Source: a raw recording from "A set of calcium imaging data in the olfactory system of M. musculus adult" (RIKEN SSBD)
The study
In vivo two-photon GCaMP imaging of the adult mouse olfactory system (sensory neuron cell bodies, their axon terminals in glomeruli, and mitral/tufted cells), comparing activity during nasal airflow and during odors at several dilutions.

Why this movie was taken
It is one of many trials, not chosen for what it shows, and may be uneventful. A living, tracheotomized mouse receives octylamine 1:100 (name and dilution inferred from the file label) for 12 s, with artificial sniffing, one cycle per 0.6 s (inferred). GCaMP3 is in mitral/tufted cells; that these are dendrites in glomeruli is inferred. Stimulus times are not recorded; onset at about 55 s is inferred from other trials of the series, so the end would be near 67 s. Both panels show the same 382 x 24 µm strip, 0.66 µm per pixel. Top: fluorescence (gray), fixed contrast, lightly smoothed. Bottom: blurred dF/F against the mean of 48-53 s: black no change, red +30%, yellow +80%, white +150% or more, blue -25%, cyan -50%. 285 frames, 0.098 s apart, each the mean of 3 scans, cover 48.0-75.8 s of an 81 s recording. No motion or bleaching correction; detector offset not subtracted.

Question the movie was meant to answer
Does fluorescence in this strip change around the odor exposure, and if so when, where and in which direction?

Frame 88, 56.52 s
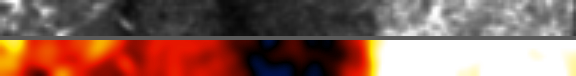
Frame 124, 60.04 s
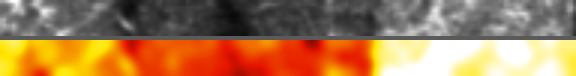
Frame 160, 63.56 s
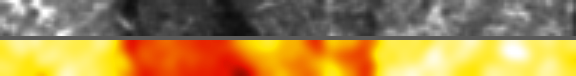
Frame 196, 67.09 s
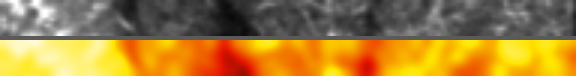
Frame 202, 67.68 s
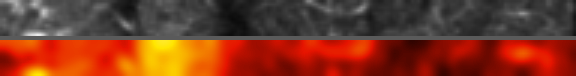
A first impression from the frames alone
The rank order of activity inverts between odor and after-odor, giving a distinct persistent after-pattern. Early in the odor the far block is by far the highest (about +150%) and the other regions are lower. After offset the far block is lowest (near 0, later about +20-45%), while the brighter end and the zone between the darkest gaps are highest (+60-100%) and the curved-process tufts sit between. The pattern persists to the last frame and is not a scaled-down odor pattern. Offset activity that differs from the odor response is known in mitral/tufted dendrites, so the class of effect is not new. Near-complete reversal across adjacent regions, lasting at least 8 s, is worth measuring. Inference: prior drive may set the after-state, with the strongest responder left most adapted or inhibited.

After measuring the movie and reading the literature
Olfactory bulb activity reorders after an odor ends
In 3 of 3 repeats of one odor in one strip of mouse olfactory bulb, the part that first answered most strongly became the weakest for about six seconds after the odor stopped, while neighbouring parts stayed raised; similar after-patterns are already published.

Does the bulb's output pattern turn over when an odor ends? Partly, and two limits come first. No blank, other odor or dilution could be opened, so the cause is untested; and the reversed order does not last to the final frame in every trial.

Seen in 3 of 3 trials of one strip: the far block is strongest early in the odor (9 of 9 sniff windows) and weakest from 67.6 to 73 s (27 of 27), whichever intensity measure is used. Early and after patterns are anticorrelated across the strip, and more so once baseline brightness is removed (-0.82, -0.76, -0.72). The after-pattern repeats at r 0.92-0.97 and alignment is stable to half a pixel. Averaging three scans and a 4 um blur could not create such changes; detector offset and clipping do distort the percentages.

Calling it a near-complete inversion lasting to the end goes too far. By 73-75.8 s the far block is lowest in only half the windows in two trials, having recovered to the level of the curved region. The bright end ranks first or second after odor, and whether it or the middle zone leads depends on the measure. Reordering starts during exposure, as the far block declines. The raw positive match between late-odor and after patterns (0.61-0.72) is mostly shared brightness.

The reader's mechanism, that the strongest responder is left most adapted, fits the far block but not the bright end, which was strongly driven and stayed high. The far block returns to about baseline rather than clearly below it, so inhibition there is not shown. I favour adaptation plus release from inhibition in the middle zone, at about even odds. The middle zone rises across offset in 3 of 3, beyond any sham step within the odor, but in two trials its later wander is as large. Lingering odor is the strong rival: sniff modulation stays above baseline and the raw first-moments pattern resembles the after-pattern in all three trials, though after brightness correction in only one.

The class is in print. PMC13066794 reports anticorrelated, persistent OFF patterns in mouse mitral/tufted dendrites and suggests release of inhibition; PMC3578271 shows OFF and rebound responses in neighbouring cells. What is left here is the preparation: 12 s octylamine under imposed sniffing. The source paper could not be identified.

One small lead: sniff-locked signals after odor are larger than baseline, and in the far block peak later than during odor, limited by phase drift and the missing sniff trace.

Verdict: real, repeatable within one strip, overstated in extent and duration, and of a known kind.

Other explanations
1) Residual low-concentration odor with sensitive glomeruli staying on (about 40%; may coexist). FOR: after-odor signals rise and stay sniff-modulated above baseline in A, C and D in 3 of 3 (D 6.4-7.7 v 1.4-3.4); raw dF in the first 0.3 s correlates with the after pattern in 3 of 3 (0.75, 0.57, 0.61). AGAINST: with brightness removed that match is 0.80, 0.07, 0.02, so it holds only in trial 1. The dilution series needed was not available.
2) Slow GCaMP3 decay alone (<5%): B rises at offset; A and D fall, then rise again.
3) Motion, focus, bleaching (<3%): registration stable, changes differ by region and repeat.
4) Display and averaging: 3-scan averaging (0.098 s) and a 4 um blur cannot reverse regions tens of um wide over seconds. Detector offset and white clipping do distort dF/F sizes; gray appears to have about 36 units removed, and the A/B order depends on it. D's fall holds in all three measures. The excerpt ends at 75.8 s, so final recovery is unseen.
5) Peripheral sensory-neuron adaptation rather than a bulb circuit: not separable here.

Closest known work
PMC13066794 (passages opened; iScience 2026), the nearest: two-photon imaging of mitral/tufted dendrites in glomeruli; ON and OFF patterns anticorrelated (median angle 123.8 deg, 4 odors, 7 sessions, 4 mice), persisting for seconds. Same: compartment, reversed after-pattern, persistence, release from inhibition suggested. Differs: awake, GCaMP6f, 5 s odors, hundreds of glomeruli. Left as new here: only the conditions (tracheotomized, imposed sniffing, 12 s octylamine).
PMC3578271 (passages opened): juxtaglomerular OFF responses and rebound after inhibition. Same: offset excitation. Differs: other cells, 2 s pulses.
PMC11908152 (passages opened): non-monotonic mitral/tufted glomeruli, commonest among sensitive ones. Same: bears on the washout rival. Differs: passages read concern concentration, not offset.
PMC5719977 (abstract opening only): mitral cells adapt to continuous odor. PMC5457525 (abstract opening only): distinct ON and OFF ensembles in insects.

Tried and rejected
Full rank inversion. Reversed order lasting to the final frame: only 1 of 3 in dF. A scaled copy of the early odor pattern: explains none of the spatial variance; the late-odor copy explains 46, 39, 22%, mostly shared brightness. Inversion within each region: inconsistent signs (B +0.99, +0.92, -0.29; D +0.57, +0.38, +0.58; A -0.83, -0.36, 0.07; C -0.61, -0.09, +0.67), so the effect lies between regions. Low-dose match in the first 0.3 s: one trial of 3 after correction. Drift, focus, repeated frames: excluded. Suppression of D below baseline: at most brief, 2 of 3 trials, and small.

